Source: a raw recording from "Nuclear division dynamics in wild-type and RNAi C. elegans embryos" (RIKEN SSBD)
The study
A collection of 3D time-lapse recordings of early C. elegans embryos, either wild type or with one gene silenced by RNAi, made to measure nuclear division dynamics.

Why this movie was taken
It is one of the wild-type (N2) recordings in the collection; no gene is silenced. It was not selected for what it shows and may be uneventful. Imaging is label-free DIC: there is no fluorescent marker, and contrast comes from differences in optical path within the embryo. The six panels (three across, two down) are six focal planes of the same embryo, 3.5 µm apart, in reading order, so a nucleus can pass from one panel to the next and the same object may appear blurred in neighbouring panels. The planes span 17.5 µm from first to last. Scale 0.158 µm per pixel; no scale bar or clock is visible in the first and last usable frames. There are 180 frames, 40 s apart, from 0 to 119.3 min; time since fertilisation is not recorded. Anterior is not marked. Each frame was shrunk and divided by its median brightness, so overall brightness changes between frames are not informative. Fifteen frames are missing from this copy and appear black; this is not a biological event.

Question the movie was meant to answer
When and where do nuclei divide in this wild-type embryo, and how do their number, position and timing change over the recording?

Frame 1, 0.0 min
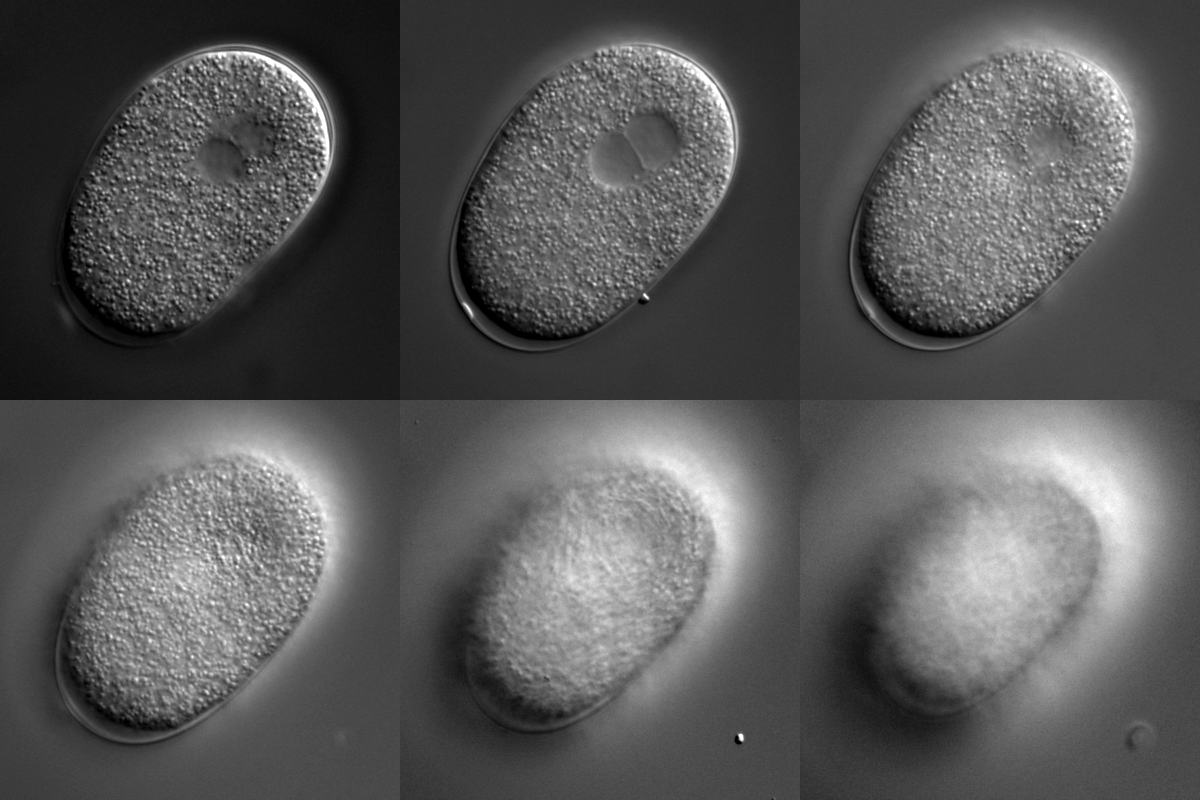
The embryo is a fertilised one-cell zygote, P0, shortly before its first mitosis. Its cytoplasm is packed with yolk and lipid granules, which scatter light and give the grainy DIC texture; nuclei exclude these granules and so appear as smooth discs.

Two such discs lie pressed together in the second plane, with a sharp boundary between them. These are the egg and sperm pronuclei, which have met but still keep separate envelopes. They sit well off-centre, toward one end. In wild-type zygotes the sperm-derived centrosomes nucleate microtubules along which dynein draws the egg pronucleus to the sperm pronucleus, and they meet in the posterior half, so the end nearest them is probably posterior. The surface shows no furrow, and the embryo fills its eggshell except for a fluid-filled gap at the opposite end.

From other work, the joined pronuclei should next move to the centre and rotate, so that the spindle forms along the long axis. PAR-protein polarity then pulls the spindle posteriorly, yielding a larger AB and a smaller P1 that divide at different times. With no gene silenced, the recording will measure this normal sequence of divisions. Centrosomes, spindle and PAR proteins are not directly visible here.

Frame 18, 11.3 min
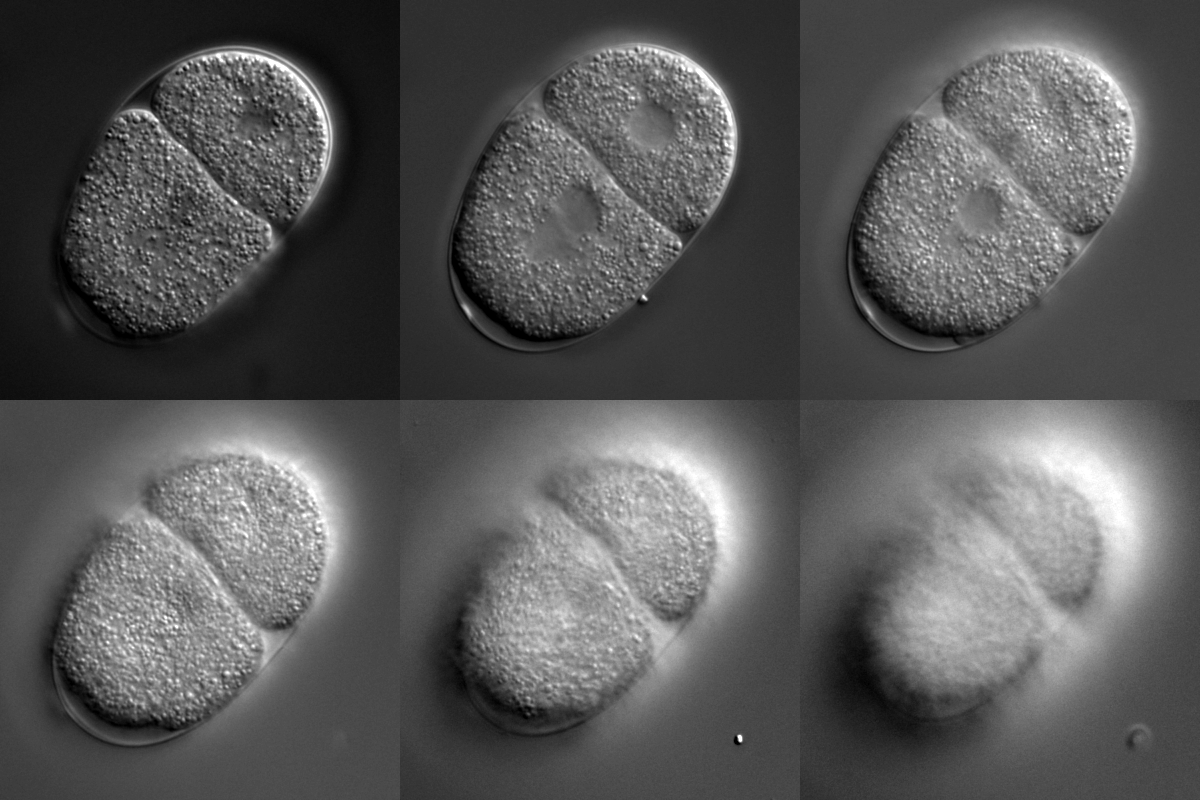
P0 has completed its first mitosis and divided unequally into a larger AB and a smaller P1. By 2.0 min the pronuclei had moved to the cell centre. By 4.0 min their sharp outlines had gone, leaving a small granule-poor area, consistent with envelope breakdown and spindle assembly. At 5.3 min a granule-free band stretched along the long axis, with one end reaching close to the P1 end, as expected of an anaphase spindle separating its chromatids. The furrow was cutting in from both sides by 7.3 min and a complete boundary separates the cells now, so division from pronuclear centring to cytokinesis took under 10 min.

The smaller cell formed at the end nearest the original pronuclear meeting, which supports that end being posterior. PAR-dependent cortical pulling on the spindle probably set the off-centre cut. Each daughter has rebuilt a nucleus. AB's lies close to the shared boundary, beside a granule-free zone that may be a centrosomal aster.

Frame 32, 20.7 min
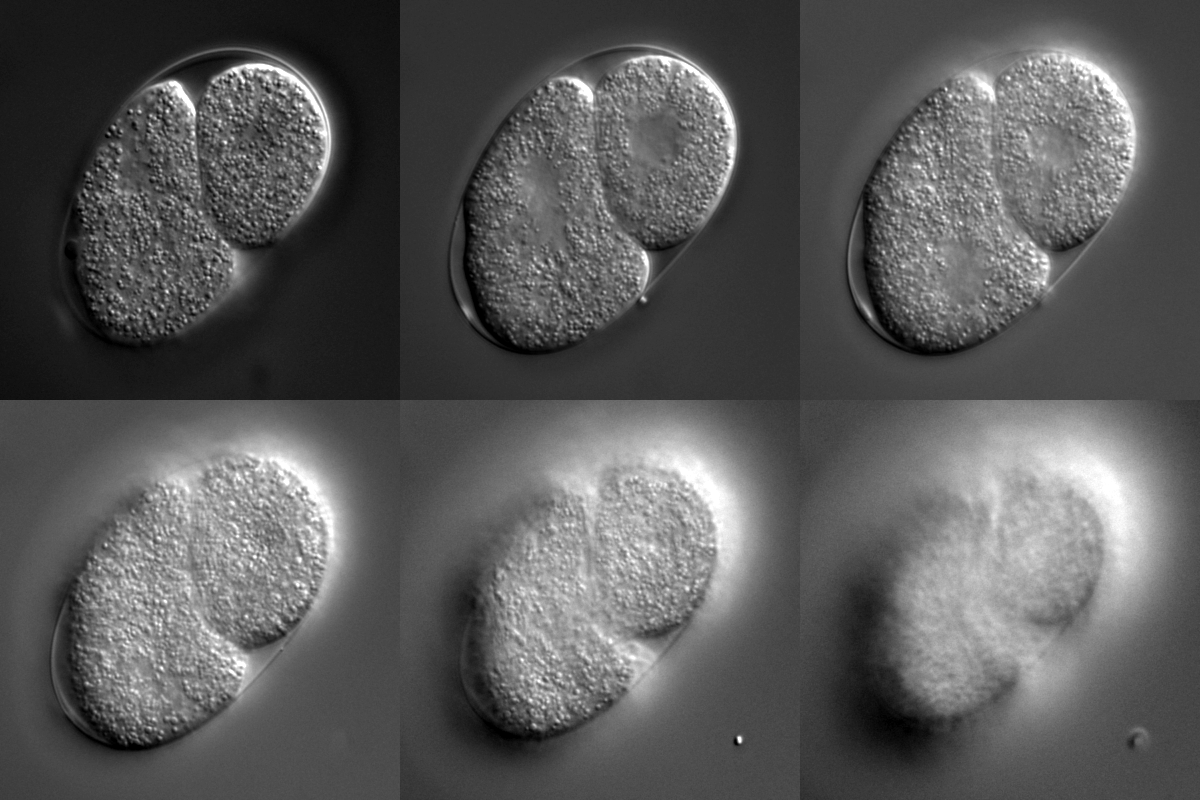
AB is dividing ahead of P1. AB's nucleus swelled and moved from beside the shared boundary to the cell centre by 16.0 min, consistent with interphase and prophase growth and centring by microtubule forces. By 19.3 min its crisp disc had become a smaller, ragged clearing, suggesting envelope breakdown and spindle assembly, while P1's nucleus was still round and sharp-edged. AB has now elongated, with a granule-poor zone toward each end in different focal planes, as expected of an anaphase spindle tilted in depth. No complete boundary divides it yet.

The change of shape took under 1.4 min. One end of AB slid alongside P1, pushing P1 aside and turning their boundary, probably because the rigid eggshell leaves too little width for the lengthening cell. In wild type, that end becomes ABp and marks dorsal.

P1's nuclear edge has softened, so it may be entering mitosis. Its lag is normally attributed to PAR-dependent enrichment of PLK-1 and CDC-25 in AB, plus stronger checkpoint delay in P1.

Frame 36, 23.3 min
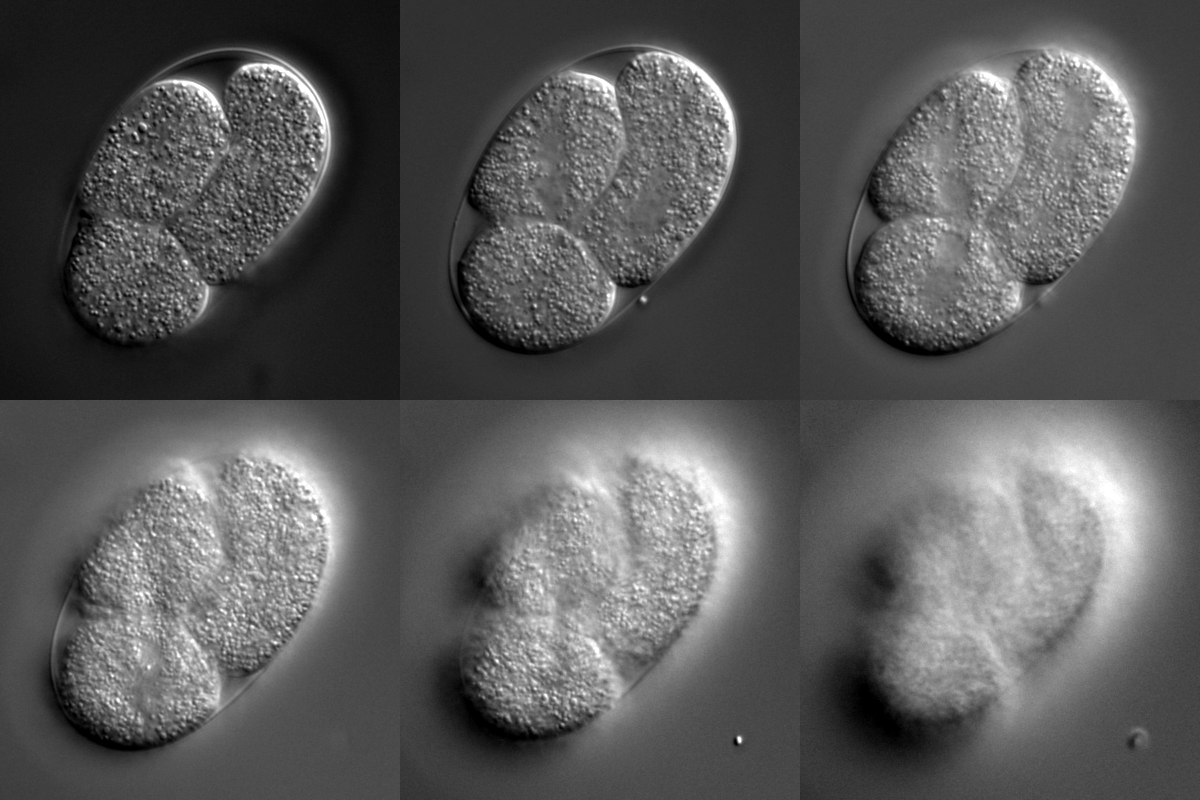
AB is finishing cytokinesis while P1 follows it through mitosis. AB's furrow had cut deeply from its outer side by 22.0 min. By 22.7 min a complete boundary crossed the uppermost plane, and now ABa, the rounded anterior daughter, and ABp, the one alongside P1, are distinct. A smooth, granule-poor strip still joins them in the middle planes, probably the compressed spindle midzone, so final separation may not be complete. Actomyosin constriction would normally drive this closure. A clearing in ABa beside the new boundary probably contains its re-forming nucleus.

P1's clearing had lost its round outline by 22.0 min, and P1 has since elongated along the embryo's long axis. Granule-poor areas now lie toward both of its ends, best seen in neighbouring planes, consistent with a tilted anaphase spindle; no furrow is visible. P1 therefore trails AB by roughly 2 min. Its lengthening end now presses against ABa, where its daughter EMS is expected to form, with P2 at the posterior end.

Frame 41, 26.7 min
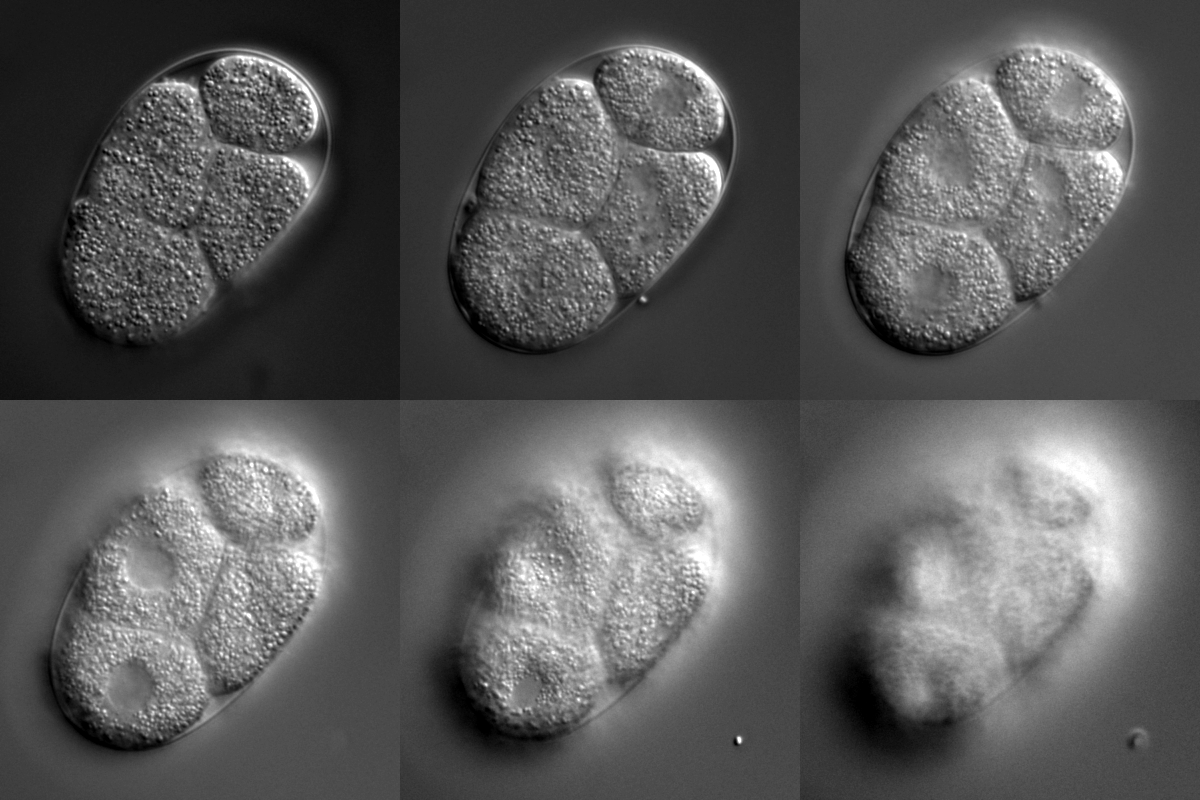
P1 has completed its division, giving the four-cell embryo: ABa at the anterior end, ABp dorsal, EMS ventral and P2 posterior. P1 showed no furrow at 23.3 min, but by 24.0 min a boundary already crossed it in the shallowest plane, while a granule-poor strip still joined its halves deeper. By 24.7 min the boundary was complete, so P1's cleavage trailed AB's by about 1.5–2 min. The cut left P2 smaller than EMS, consistent with renewed PAR-dependent spindle displacement in the germline lineage.

ABa and ABp have now separated in the middle planes, and the notch between them has closed as they flattened together, probably through post-mitotic relaxation of cortical tension and adhesion. Their nuclei swelled into clear discs by 25.3 min, and ABp's then moved from beside ABa toward its cell centre. EMS and P2 show smaller, softer clearings in shallower planes, fitting their later mitotic exit.

P2 now touches ABp and EMS but not ABa. In other work, this contact lets P2 signal through Notch to ABp and through Wnt to EMS.

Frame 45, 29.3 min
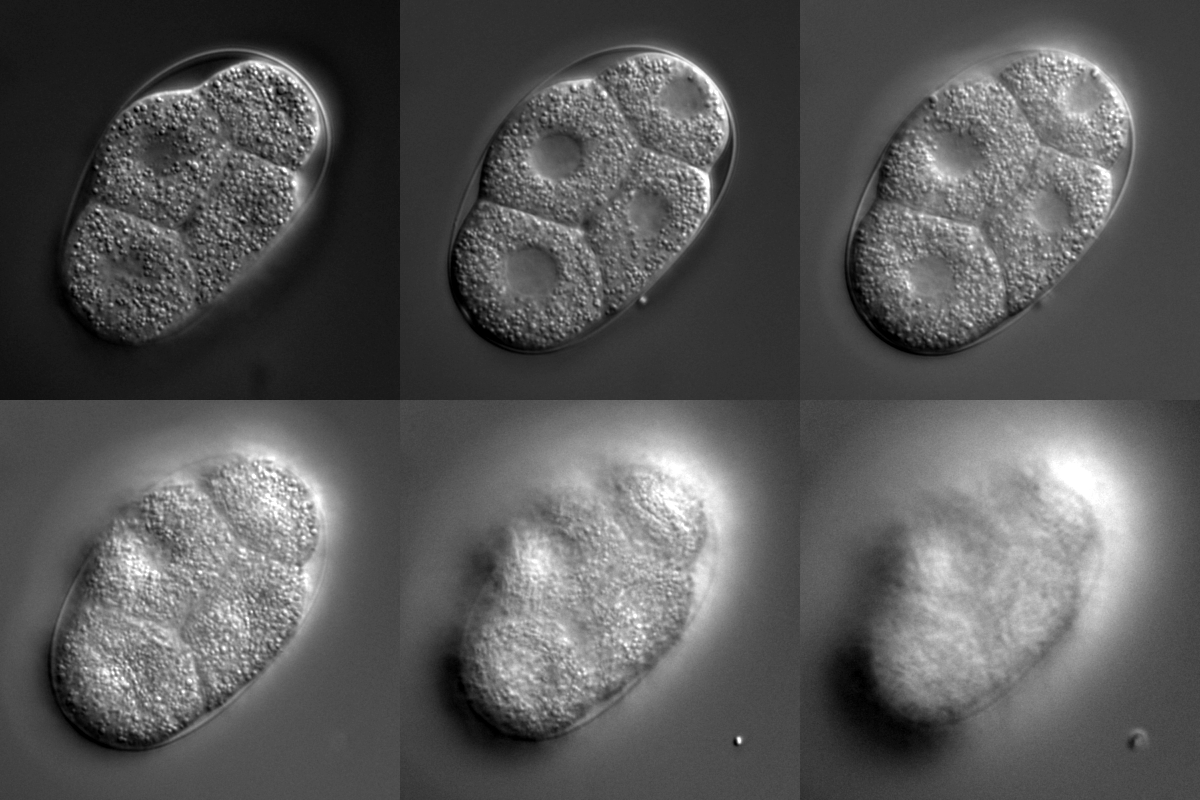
The four-cell embryo is in interphase: each of the four cells holds one round nucleus, and none is dividing. ABa and ABp carry the largest, crispest discs, while those of EMS and P2 have grown from soft patches into smaller, clear nuclei. This fits the lag carried over from P1, and nuclear import after mitosis probably drives the swelling.

The ABa and ABp nuclei rose together by about 4–6 µm, from between the third and fourth planes to near the second, while those of EMS and P2 stayed between the second and third. All four nuclei now lie at similar depth. Because debris on the eggshell stays in focus, the shell did not move, and because the EMS and P2 nuclei kept their depth, rolling of the whole embryo is unlikely. The AB nuclei are probably being centred within their cells, for which microtubule pulling is the usual explanation, though shifts of the AB cells may contribute.

EMS's nucleus has moved about 3–4 µm away from P2 to the middle of its cell and toward the ventral surface. The P2–ABp contact has straightened as P2 lost its roundness, probably through post-mitotic cortical relaxation.

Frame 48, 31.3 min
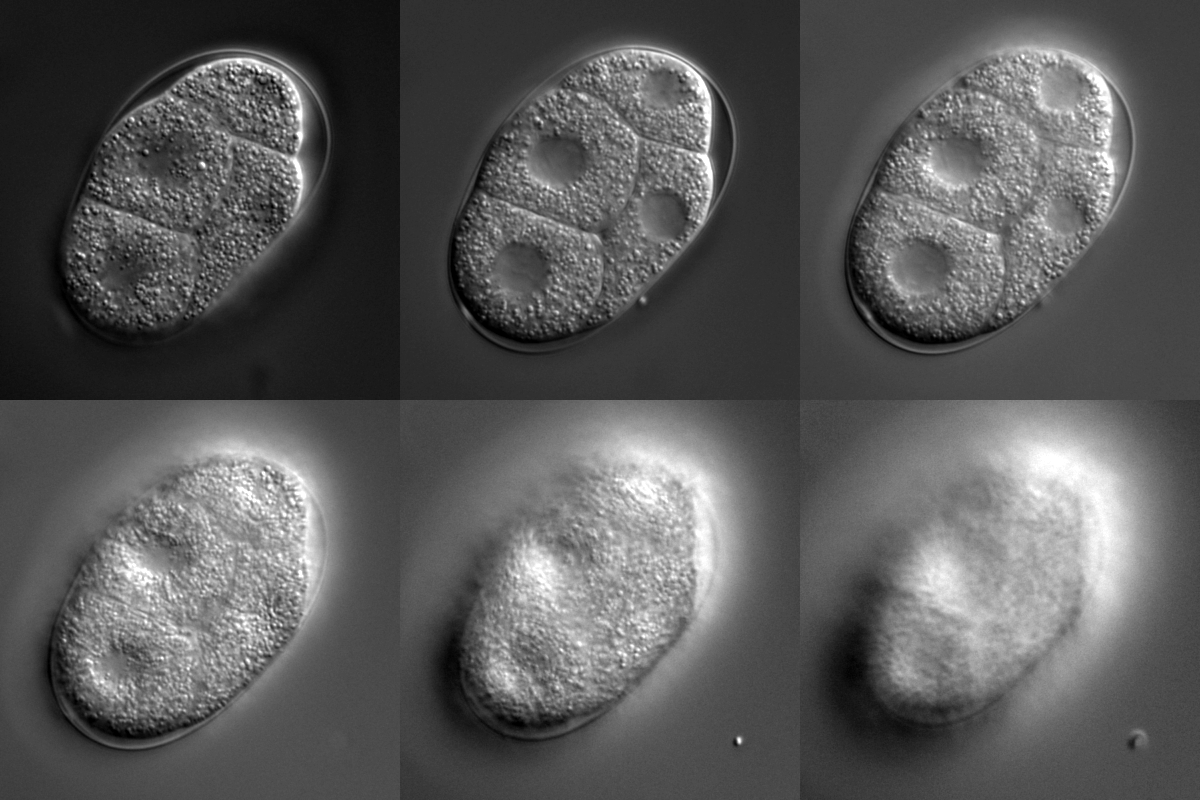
The four cells remain in interphase and are settling into tighter contact. P2 changes most: it loses its rounded shape and spreads along ABp, so the notch between them largely fills in the second plane while the joint P2–EMS surface flattens away from the shell on the posterior ventral side. The fluid-filled space has shifted from the dorsal notch to that side, and a thin gap has opened beside ABa. The fluid is probably just redistributing as the cells change shape; cortical relaxation and cadherin-based adhesion would explain this.

All four nuclei keep round, sharp edges, so no envelope has broken down. The AB nuclei may have settled slightly deeper, by about 1 µm or less, while those of EMS and P2 have kept their depth. P2's nucleus has moved about 3 µm toward the ABp side, keeping pace with its cell. EMS's nucleus sits midway along the cell but close to its outer, ventral surface; in other work, P2's Wnt and MES-1 signals later turn EMS's nucleus and centrosomes so that its spindle points at P2 (PMC11030239).

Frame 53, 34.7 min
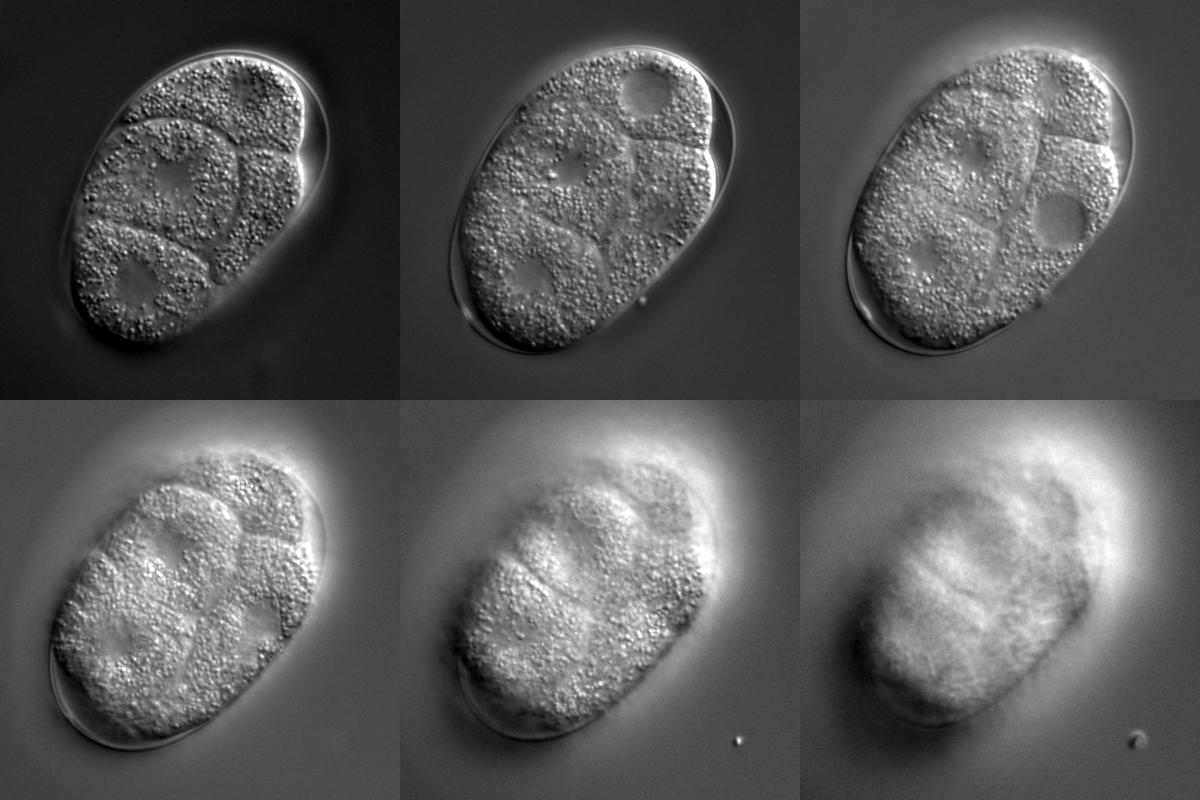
ABa and ABp have entered mitosis together, while EMS and P2 are still in interphase. Both AB nuclei lost their broad, crisp discs between about 32.0 and 33.3 min and became smaller, ragged clearings, consistent with envelope breakdown and spindle assembly. This comes about 14 min after their mother AB divided.

The AB cells changed shape sharply between 34.0 and 34.7 min: ABp became strongly rounded in the top plane, and the ABa–ABp boundary came into clear view in the fifth. Each AB cell now has granule-poor areas in both the first and fourth planes, about 10 µm apart. They are probably rounding and lengthening in depth as anaphase separates the spindle poles. The spindles would then lie roughly along the left–right axis, although no furrow is visible yet.

The EMS and P2 nuclei have enlarged but remain round and sharp-edged, preserving their lag. EMS's has shifted deeper, to the third plane, and P2's shallower, to the second, probably partly because the reshaping AB cells displace their neighbours.

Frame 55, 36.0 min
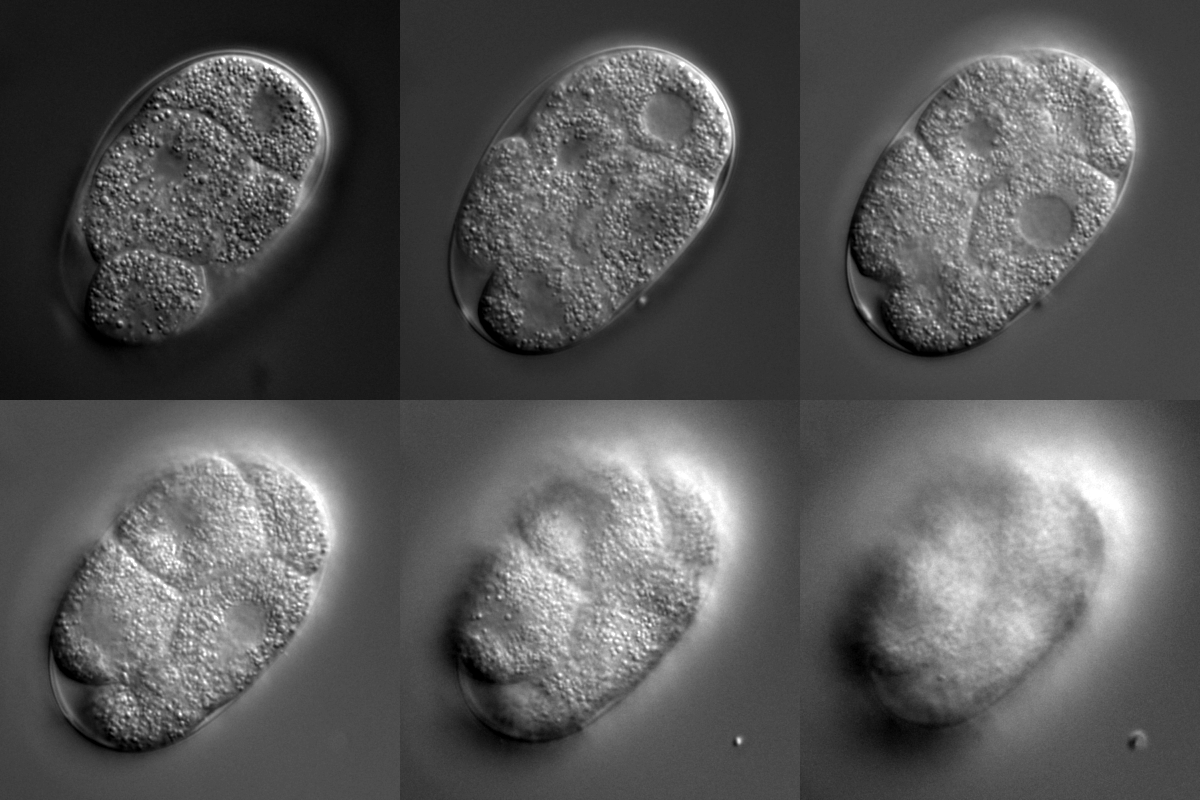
ABa and ABp are dividing roughly left–right while their dividing halves skew against each other. In the shallow planes the anterior half of ABa rounds up at the anterior end, with ABp's shallow half behind it. In the fourth and fifth planes, the deeper halves lie further posterior. A notch at ABa's anterior side, seen from 35.3 min and deeper now, probably marks its cleavage furrow. Complete separation is not visible for either cell.

If the first plane is nearest the viewer, the anterior and dorsal positions make it the left side. The forward halves would then become ABal and ABpl, and the rear ones ABar and ABpr, the normal handedness. In other work, chiral actomyosin cortical flows produce this skew, setting left–right asymmetry; flows are not visible here.

The crowding halves probably pushed P2 into the posterior gap, which has nearly closed, while fluid now collects beside the anterior notch. EMS and P2 keep round nuclei, so both still lag.

